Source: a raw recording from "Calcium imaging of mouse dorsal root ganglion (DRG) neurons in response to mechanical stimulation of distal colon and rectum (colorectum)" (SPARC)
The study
The authors keep mouse dorsal root ganglia (DRGs) connected to the colorectum ex vivo, stimulate the gut mechanically and then chemically, and record which sensory neurons respond and in which ganglia.

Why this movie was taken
It is one of many recordings collected to map these responses; nobody chose it for what it shows. It films the L2 ganglion of a 20.8-week male, zymosan group (treatment not detailed). VGLUT2 sensory neurons express the calcium sensor GCaMP6f (brighter when calcium rises). Only a small share of a ganglion's neurons serve the colon. Judging by the file name, the stimulus is probably graded distension (steps from 15 to 60 mmHg); onset times are not recorded. Top panel: widefield fluorescence, reduced in size. Bottom panel: same field, aligned, each spot's rise over baseline relative to its surroundings (black none, white 4%), lightly smoothed. It hides field-wide changes; focus shifts, movement or debris can light it up, and rings or crescents during tissue shifts are probably dust on the optics. 175 frames, 0 to 34.8 s, one kept in 12 of 2100, so brief events can be missed. Scale not recorded; the record's pixel size and frame rate don't fit this file.

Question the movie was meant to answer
Do any neurons in this ganglion change calcium during the recording, and if so which, when and for how long?

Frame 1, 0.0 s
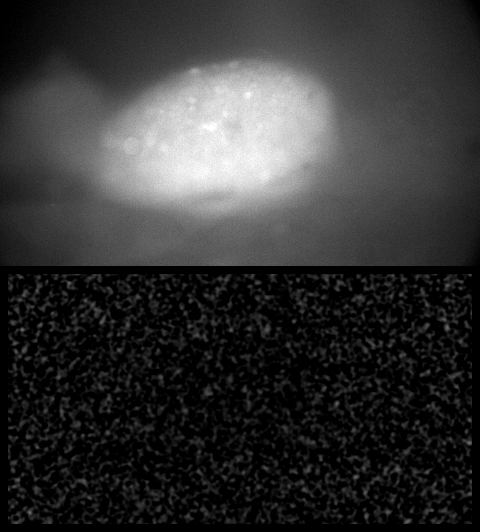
The L2 ganglion holds the cell bodies of sensory neurons, each with one axon that splits into a branch to the periphery and a branch to the spinal cord. A small share send the peripheral branch to the colon, at upper lumbar levels mainly through the splanchnic nerves; tracing places most of these in T10 to L1 (PMC12401814), so L2 may hold few. From other work, stretching the gut wall opens mechanosensitive channels in their endings. Spikes then travel to the ganglion and can invade the soma, where voltage-gated channels admit calcium and GCaMP6f brightens, returning to baseline within about 1 to 2 s (PMC6513768). Distension, if that is the stimulus, should therefore pick out a few scattered somata, those with higher thresholds joining as pressure rises. Zymosan is commonly used to sensitise colonic afferents, but one ganglion without a control cannot test that.

The ganglion now looks to be at rest. Its oval body glows with the pooled fluorescence of many stacked, out-of-focus neurons, and a few somata stand out toward the middle and upper margin. Their brightness probably reflects indicator level, depth or resting calcium (some could be autofluorescent), and does not by itself mean firing. A round body near one end is more than twice as wide as these cells, with a flat interior and a sharp, shadowed rim, so it may be a bubble or droplet rather than a large soma. In the rise-over-baseline map no cell-sized spot exceeds the grain, which is weaker over the bright ganglion than outside it, so no neuron shows a detectable calcium rise yet.

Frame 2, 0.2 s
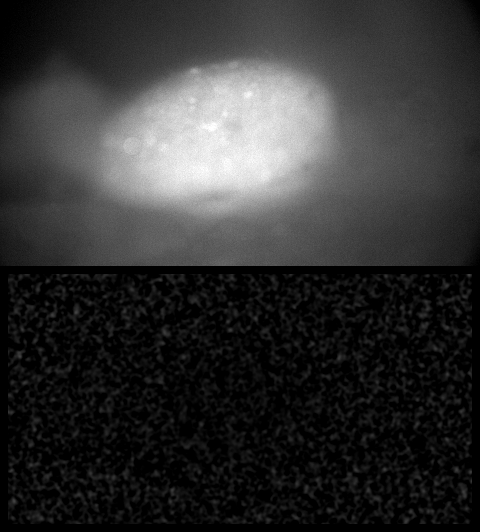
The ganglion's neurons stay quiet over these 0.2 s: no soma shows a calcium rise above the grain of the map. The grain is about a quarter weaker over the bright ganglion than beyond its edge, and weaker everywhere than a moment ago, as noise would be. The bright somata toward the middle keep their places and look much the same, which fits the idea that their glow reflects indicator level, depth or steady resting calcium rather than a burst of firing.

The interval is long enough for GCaMP6f to begin reporting a burst, since from other work it brightens within tens to hundreds of milliseconds of spikes. The silence therefore suggests that no neuron in view has just started firing strongly, probably because the gut has not yet been stimulated. A single spike, or activity in a deep, blurred cell, could still go undetected.

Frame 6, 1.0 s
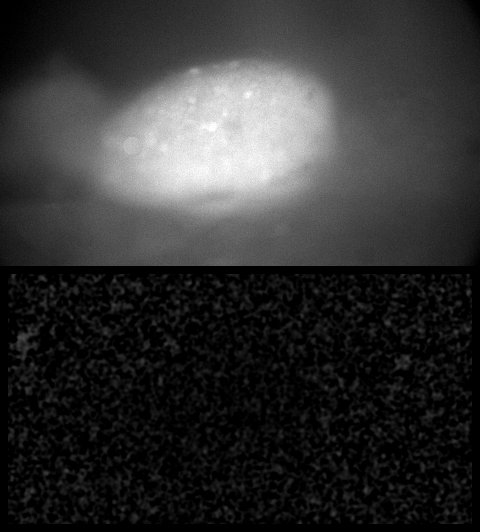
The ganglion's neurons still show no detectable calcium rise through the first second. The only new signals are two faint, ragged patches, one in the dim tissue beyond each end of the ganglion. Both emerge late in the interval and stay far below the top of the 4% scale. They lie outside the body that holds the somata and appear almost together on opposite sides, so a slight shift of the preparation or its focus, or dust against moving tissue, explains them better than firing. A calcium signal in axons of the attached nerve or root is harder to exclude for the patch on the dim lobe, but it would more likely follow the fibres.

Within the ganglion, the bright somata keep their relative brightness for nearly a second, long enough for a sustained burst to register in GCaMP6f. This strengthens the view that colonic afferents here are not yet being driven strongly, though the pressure at this moment is unknown.

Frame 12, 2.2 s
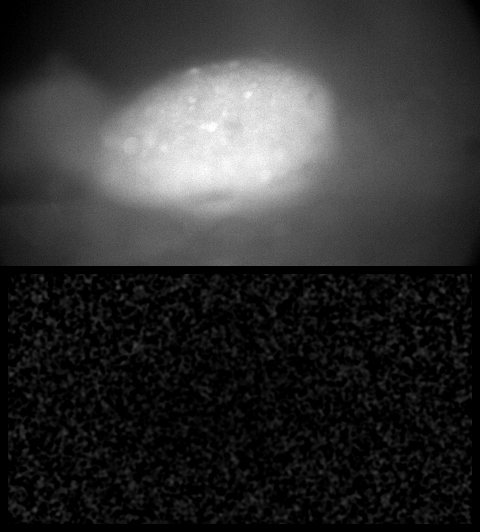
The ganglion's neurons remain quiet to 2.2 s, with no soma showing a calcium rise that stands clear of the grain and lasts. The patch on the dim lobe strengthens slightly by 1.2 s, is still there at 1.4 s and is almost gone by 1.6 s, while the one beyond the opposite end fades sooner. Such an abrupt loss is faster than GCaMP6f usually fades in a soma after a burst, and nothing spreads along a fibre path, which favours a brief tissue or focus shift over axonal firing.

Around 1.4 to 1.6 s, a faint streak at one end of the ganglion and a tiny spot on its upper margin come and go. Both lie where bright tissue meets dark, so slight movement probably made them, although a brief, weak response in a neuron at the upper margin cannot be ruled out.

The gut is therefore probably still unstimulated, or below the threshold of any colonic afferents in view.

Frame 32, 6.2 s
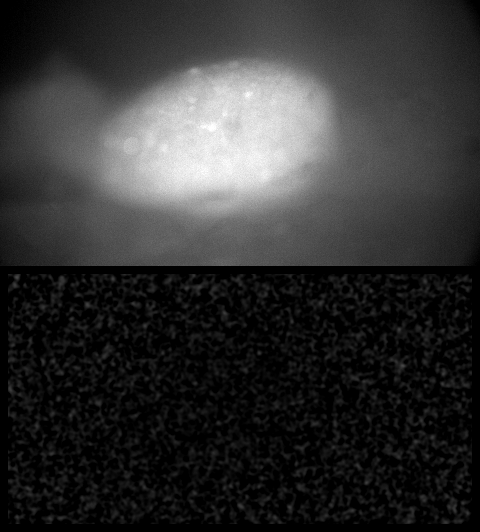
The ganglion's neurons stay at rest through these four seconds. No soma brightens beyond the flickering grain of the map, and the patches beyond the two ends of the ganglion do not return, so nothing suggests repeated firing in the attached nerve or root.

A colonic afferent firing steadily under sustained stretch should hold its soma's calcium up for as long as it fires, and four seconds is ample time for GCaMP6f to show that. The visible neurons are therefore probably receiving no effective stimulus, either because distension has not begun or because the pressure is still below their thresholds. It is also possible that none of the cells in focus serves the colon. The quiet also argues against strong ongoing discharge in these cells, though sparse single spikes would be lost in the grain, and slow or steady firing could be absorbed into the baseline.

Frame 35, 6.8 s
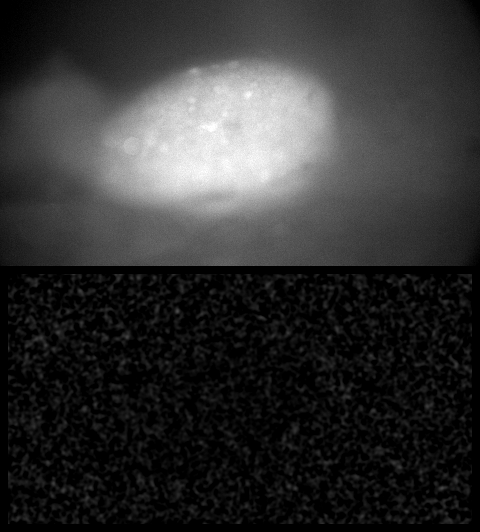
The ganglion's neurons stay at rest from 6.2 to 6.8 s. No soma holds a calcium rise above the grain of the map, and the faint flecks over the ganglion and the dim lobe change from one moment to the next instead of building at one cell, as GCaMP6f would in a neuron that had begun to fire. The bright central cells and those near the upper margin keep the same brightness and sharpness, so neither firing nor a focus change is evident.

This adds only a little to the earlier quiet: no strong burst in a visible neuron has begun and lasted here, so any stimulus so far has probably not reached threshold for these cells. Isolated spikes, or responses in deeper, blurred cells, could still be missed.

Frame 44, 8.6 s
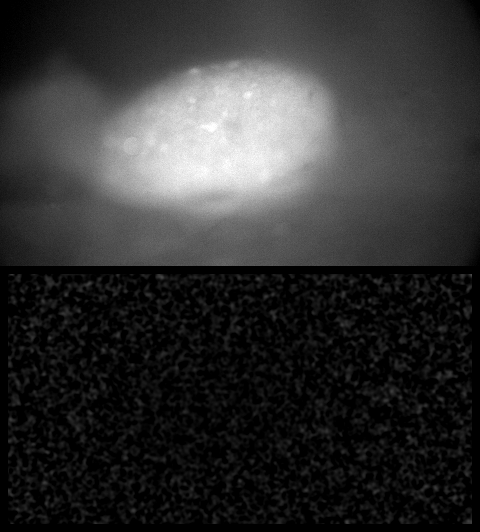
The ganglion's neurons remain at rest to 8.6 s, with no soma building a calcium rise that lasts from one moment to the next. The bright cells toward the middle stay level with their surroundings in the map. By 8.6 s the faintest smudges appear in the dim tissue beyond the end of the ganglion away from the dim lobe, but they lie outside the soma-bearing body and barely exceed the grain, so noise or a slight focus shift explains them better than axonal firing.

The grain stays weaker over the bright body than outside it, as expected where more light is collected. A cell-sized rise of about 1% in an in-focus soma should therefore usually show, which makes the quiet more convincing for those cells. Any stimulus so far has probably not recruited them, though smaller rises, and deep cells diluted by overlying glow, could still pass unseen.

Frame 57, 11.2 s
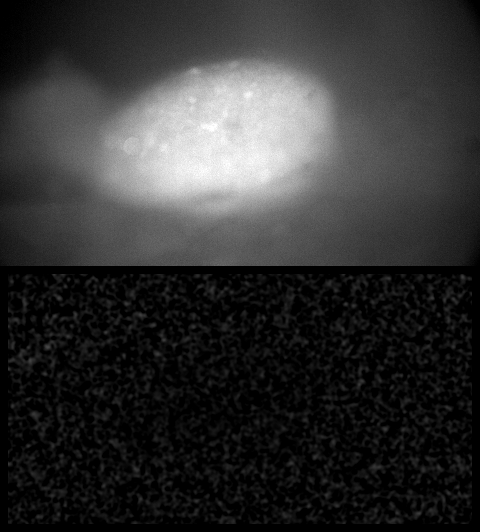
The ganglion's neurons stay at rest from 8.6 to 11.2 s. No soma, including the bright cells toward the middle, builds a calcium rise that carries over from one moment to the next. The smudges beyond the ganglion's far end do not grow into a lasting signal. A small fleck there at 10.0 s is gone by 10.4 s, and a faint cluster over the dim lobe at 11.2 s barely exceeds the grain, so neither is evidence of axonal firing.

The in-focus neurons have now gone about 11 s without a sustained response. If distension has already begun, these cells probably either do not supply the colon or have thresholds above the pressure reached. A rapidly adapting afferent, which fires only briefly as the wall stretches, would be easier to miss than one that keeps firing, so the quiet argues most strongly against sustained discharge.

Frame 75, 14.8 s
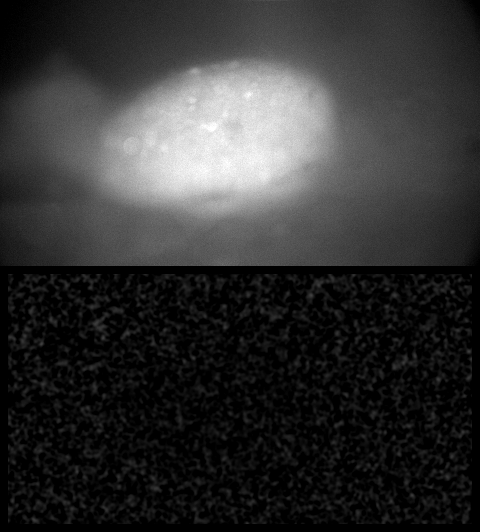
A single neuron probably fires briefly at 13.8 s, the first convincing calcium signal inside the ganglion. It lies on the half away from the dim lobe, between the bright central cells and the far end. There a cell-sized spot rises about 1% above its surroundings within one 0.2 s step, loses more than half of that in the next, and is back at baseline by about 14.4 s. GCaMP6f behaves this way after one or a few spikes: a quick rise, a slower fall and no movement. Other work in this kind of preparation resolves single spikes, usually as rises above 3% (PMC6513768); glow from overlying cells would dilute a deeper soma, which fits the absence of a distinct bright cell here. With one event in hand, noise is not fully excluded, and a repeat at the same place would settle it.

A second faint spot flickers near the ganglion's centre at 14.2 to 14.4 s, too weak to call. The bright central cells stay level, and the faint cluster beside the dim lobe and the narrow streak inside the ganglion at 14.8 s are near the grain. So one neuron may have fired, but nothing suggests a population driven by sustained stretch.

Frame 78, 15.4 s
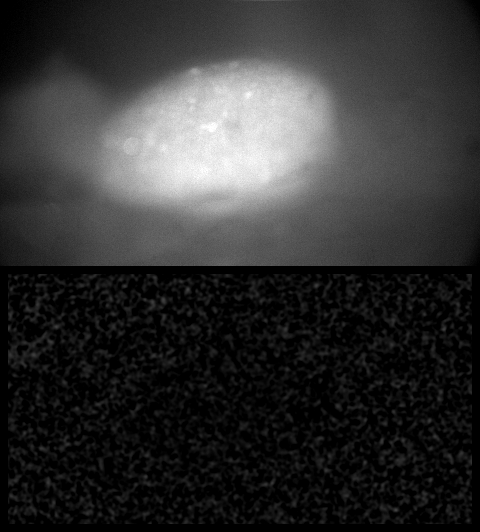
The ganglion's neurons stay at rest from 14.8 to 15.4 s, and the cell that brightened at 13.8 s remains at baseline, so its brief activity has not turned into sustained firing. The bright cells toward the middle show no calcium rise above the grain of the map. The narrow streak noted inside the ganglion at 14.8 s is not there at 15.0 s. A neuron that had begun to fire strongly would probably have kept brightening, so this supports reading the streak as noise.

The faint cluster beside the dim lobe is still hinted at by 15.0 s and lost by 15.2 s, and at 15.4 s another weak patch appears farther out along the lobe's upper edge. Both lie where dim tissue meets darker background, and neither traces a fibre path, so noise or a slight shift explains them better than axonal firing.

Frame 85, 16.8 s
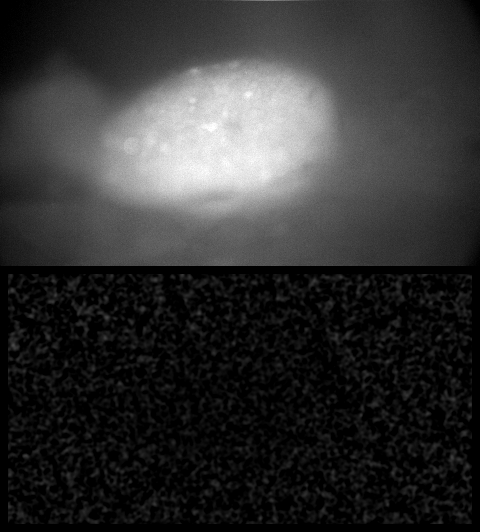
The ganglion's neurons stay at rest from 15.4 to 16.8 s. No soma builds a calcium rise, and the grain over the ganglion stays weak, including at the bright central cells and at the cell that flashed at 13.8 s. Cells toward the upper margin hold the same sharpness, so the quiet is not a result of the ganglion slipping out of focus.

The weak patch along the dim lobe's upper edge is hinted at again around 16.4 to 16.6 s, and a faint, narrow streak appears near the ganglion's margin facing that lobe, then is lost by 16.8 s. Both lie near edges between brighter and darker tissue and barely exceed the grain, so slight movement or noise explains them better than firing.

The visible cells therefore still show no sign of sustained drive from the gut, although sparse spikes or deep responses could be missed.

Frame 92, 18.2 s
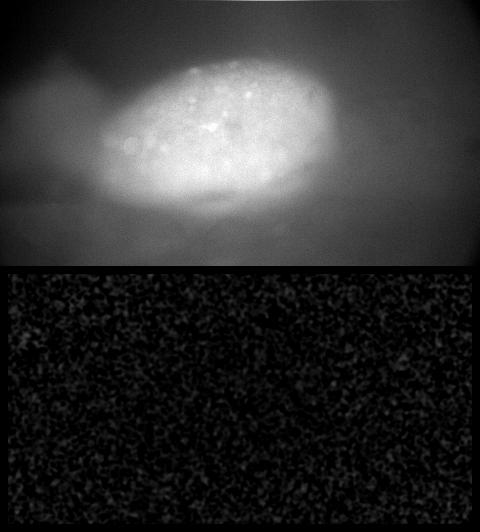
The ganglion's neurons stay at rest from 16.8 to 18.2 s. No soma, including the bright central cells and the one that flashed at 13.8 s, builds a calcium rise that carries over from one moment to the next.

At 18.2 s, faint clusters lie over the dim lobe and in the tissue beyond the ganglion's opposite end. Both barely exceed the grain and neither traces a fibre path. They recall the paired patches of the first second, though weaker, so noise or a slight tissue shift explains them better than axonal firing.

The in-focus cells have now gone just over 18 s without visible sustained drive. Whether the gut is unstimulated, below their thresholds or not supplied by these cells remains open, and brief firing could still be missed.

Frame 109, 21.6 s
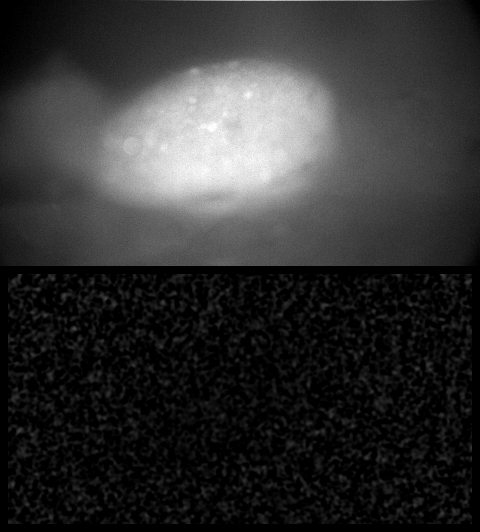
The ganglion's neurons stay at rest from 18.2 to 21.6 s. No soma, including the bright central cells and the one that flashed at 13.8 s, builds a calcium rise that carries over from one moment to the next.

The faint clusters over the dim lobe and beyond the opposite end do not grow. The lobe cluster is at most hinted at around 19.4 s, when a short, narrow streak also appears along the margin at the opposite end and is lost by 20.0 s. It lies where a streak came and went at 1.4 to 1.6 s, so slight movement of a bright edge, or dust on the optics, explains it better than axonal firing.

If pressure is being stepped upward, higher-threshold afferents should join as it rises, yet no sustained responder visibly has. That suggests the in-focus cells are either not colonic or not yet effectively stimulated, though brief or deep responses could still be missed.

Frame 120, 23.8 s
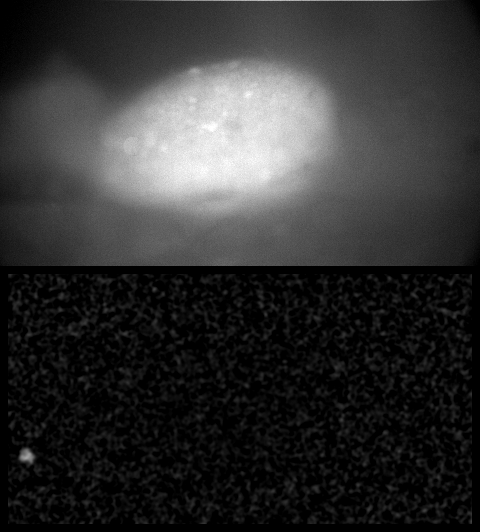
The ganglion's neurons stay at rest from 21.6 to 23.8 s, while the strongest signal so far appears outside it. In the dim tissue beyond the end nearer the dim lobe, and below that lobe, a compact spot is faint at 23.4 s and strong from 23.6 s, reaching about 2.6% of the map's 4% scale.

The spot is nearly twice as wide as the bright somata and at first barely moves, so a firing cell has to be considered. However, it lies well away from the soma-bearing body, no cell is visible there in the fluorescence, and it does not extend along a fibre. In such dim tissue a small amount of added light makes a large percentage rise, so drifting debris or a local focus shift is more likely than a displaced neuron or axon. How it fades or moves should help decide.

Inside the ganglion, neither the bright central cells nor the one that flashed at 13.8 s shows a rise.

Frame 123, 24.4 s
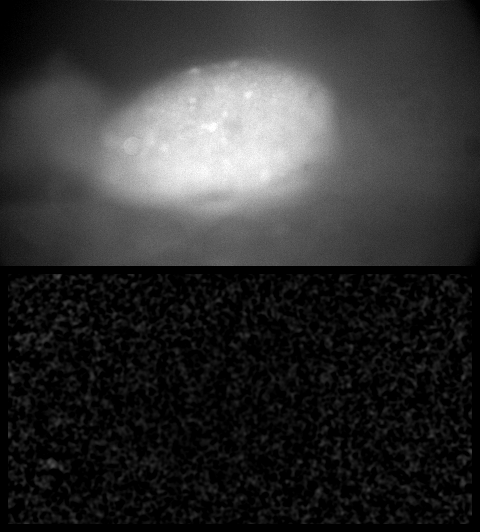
The ganglion's neurons stay at rest from 23.8 to 24.4 s, and the spot outside them now behaves like drifting material rather than a firing cell. It is still strong at 24.0 s but slightly nearer the ganglion, breaks into two weak patches by 24.2 s, and by 24.4 s only a faint remnant is left, more than one spot-width from where it was. A soma's calcium signal would fade in place. An impulse in an axon would cross the field in milliseconds, far faster than this, and the ganglion does not shift by a similar distance. A particle drifting through the bath and out of focus fits best.

No visible neuron yet shows sustained drive from the gut.

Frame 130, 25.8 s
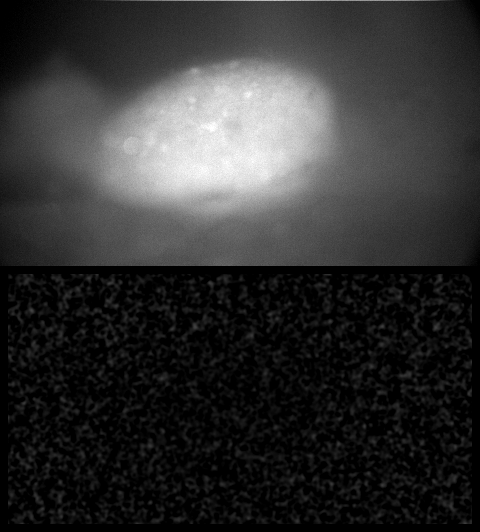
The neuron that flashed at 13.8 s brightens again at 24.6 s, in the same place and with the same time course. On the half of the ganglion away from the dim lobe, its cell-sized spot rises about 1.3% above its surroundings within one 0.2 s step, stays raised at 24.8 to 25.2 s and is at baseline by 25.4 s. The repeat at one spot, with a sharp onset and slower fall, makes noise an unlikely explanation. No shift of the ganglion accompanies it, and a focus change would affect neighbouring cells too. Brief firing in a single sensory neuron fits best, and the longer plateau suggests a few spikes rather than one. The soma is probably deep or dimly labelled, since no distinct bright cell lies there.

What drives it is unknown. Two short events more than 10 s apart do not look like a neuron held active by maintained stretch, though a brief pressure change, a gut contraction or spontaneous firing could each produce them. The drifting remnant beyond the other end is lost, and the bright central cells give no sign of sustained drive from the gut.

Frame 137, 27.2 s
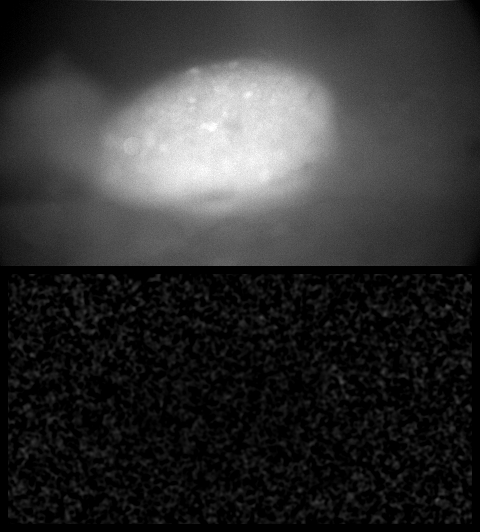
The ganglion's neurons stay quiet from 25.8 to 27.2 s, including the one that flashed at 13.8 and 24.6 s, which shows that its activity comes in isolated events rather than a continuous train. The one signal that stands out traces the ganglion's edge rather than a cell. At the end away from the dim lobe, a faint, narrow crescent appears by 26.2 s along the margin, persists at 26.4 s, is lost by 26.8 s and is hinted at again at 27.2 s, where streaks came and went at 1.4 to 1.6 s and 19.4 s. A firing soma should light up as a filled, cell-sized spot, whereas a small shift of bright tissue into the dark surroundings, or dust on the optics, would raise the signal along just such a line. Axons curving along the margin are a weaker alternative, since no fibre is visible there.

The bright in-focus neurons still show no sustained drive from the gut.

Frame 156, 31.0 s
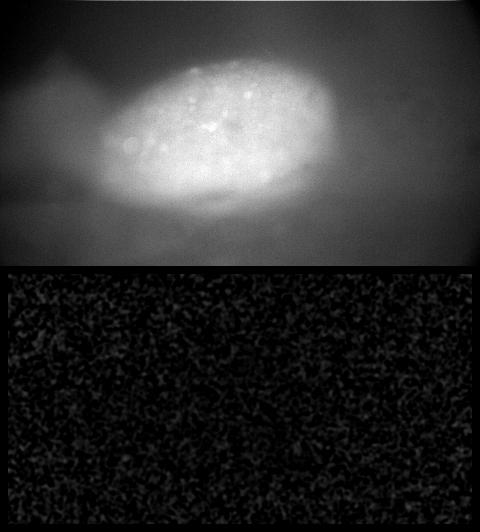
The same neuron flashes a third time at 27.8 s. Its spot rises about 1.2% above its surroundings within one 0.2 s step, falls by nearly half at 28.0 s and reaches baseline over roughly the next half second, just as at 13.8 and 24.6 s. Three events centred on one cell-sized place, each with an abrupt onset and slower fall, are what GCaMP6f shows when a soma is invaded by one or a few spikes. The gaps of about 11 and 3 s are irregular. Such sparse firing could be spontaneous, as some DRG neurons are in uninjured mice in vivo (PMC11017743), or a weak response to the gut; colorectal afferents near threshold can fire only a few spikes over seconds (PMC6513768). Without stimulus times the two cannot be separated.

No other soma, including the bright central cells, builds a calcium rise that carries over from one moment to the next. The marginal crescent returns at 30.4 to 30.6 s, again along the edge, which fits repeated slight movement or dust on the optics. Weak flecks along the dim lobe's upper edge at 29.8 and 31.0 s barely exceed the grain and trace no fibre path.

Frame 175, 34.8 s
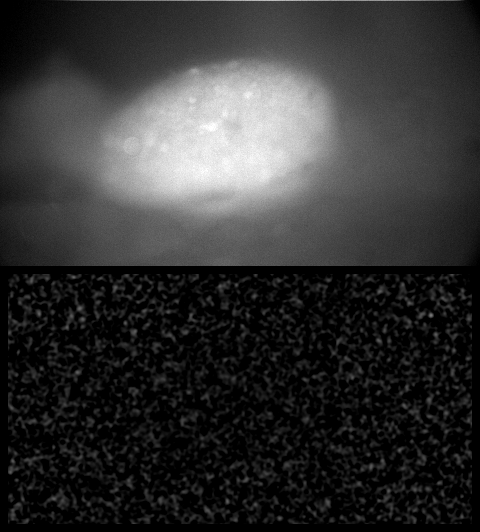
The ganglion is quiet from 31.0 to 34.8 s: the neuron that flashed at 13.8, 24.6 and 27.8 s stays at baseline, and no other soma, including the bright central cells, builds a calcium rise that lasts. A faint smudge inside the ganglion near the round body, at 31.6 s, is gone by 32.2 s and barely exceeds the grain, so it is not evidence of firing. At 34.8 s the grain strengthens across the whole field, outside the ganglion as well as within it. Neurons recruited by the gut would brighten as separate somata, so this is probably noise, perhaps from less averaging at the recording's end.

Over 34.8 s, then, one neuron gives three brief calcium transients and no neuron shows a sustained response. Either the stimulus did not effectively drive the other cells, or few or none of them supply the colon. Sparse spikes elsewhere, deep responses and steady firing hidden in the baseline remain possible, and the movie cannot show whether zymosan changed sensitivity.

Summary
The L2 ganglion holds sensory somata, a few of which should report gut stimulation. From other work, stretch-evoked spikes travel up the axon, can invade the soma and admit calcium, which GCaMP6f reports. Here one neuron, between the bright central cells and the end of the ganglion away from the dim lobe, brightened briefly three times, at 13.8, 24.6 and 27.8 s. Each time a cell-sized spot rose about 1.1 to 1.3% above its surroundings within 0.2 s and faded over roughly 0.4 to 0.8 s, as after one or a few spikes. All other visible somata stayed quiet, with no lasting rise, and the ganglion as a whole dimmed by about 1%, as its surroundings did.

The faint patches beyond both ends near 1 s were nearly gone by 1.6 s, probably tissue or focus shifts. The strongest signal, outside the ganglion at 23.4 to 24.4 s, moved as it faded, like drifting material. A crescent on the margin came and went (clearest at 26.2 to 26.4 and 30.4 to 30.6 s), which fits slight movement or dust on the optics. Stronger grain at both 0 and 34.8 s is probably from less averaging at the recording's ends.

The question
Yes, for one neuron: three transients, at 13.8, 24.6 and 27.8 s, each over in under a second. Their shared position and sharp-rise, slow-fall shape make this fairly certain. The same spot also flashed in the three other recordings of this ganglion that were compared, including both mucosal shear ones, which supports a real cell but argues against a response specific to distension. For the other in-focus somata, a brief rise of 1% would usually have shown, which argues against strong or sustained firing. Smaller or deep responses, brief firing between kept frames and steady firing hidden in the baseline remain possible. Without stimulus times, the movie cannot say whether the gut drove this neuron, or whether the rest were unstimulated, below threshold or not colonic.

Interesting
1. The neuron's irregular, isolated events look more like spontaneous or weakly driven firing than a response to maintained pressure; confidence in firing is fairly high, in its cause low. From other work, about a tenth of DRG neurons in control mice were spontaneously active in vivo, and about three times as many after inflammation (PMC11017743). All 2100 frames, a stimulus-free recording and silencing of the nerve with local anaesthetic would test this.

2. A few somata stay much brighter than their neighbours throughout, while the active neuron is not distinct in the fluorescence. The bright cells may express more indicator, lie shallower, hold higher resting calcium or be autofluorescent. That the brightness is steady is fairly certain; its cause is not. Calcium-insensitive excitation, a reporter-negative ganglion and a depolarising stimulus such as high potassium would separate these.

3. If this neuron supplies the colon, its firing could follow gut contractions; that is a guess. Retrograde labelling from the colon and a pressure record aligned with the calcium trace would test it.

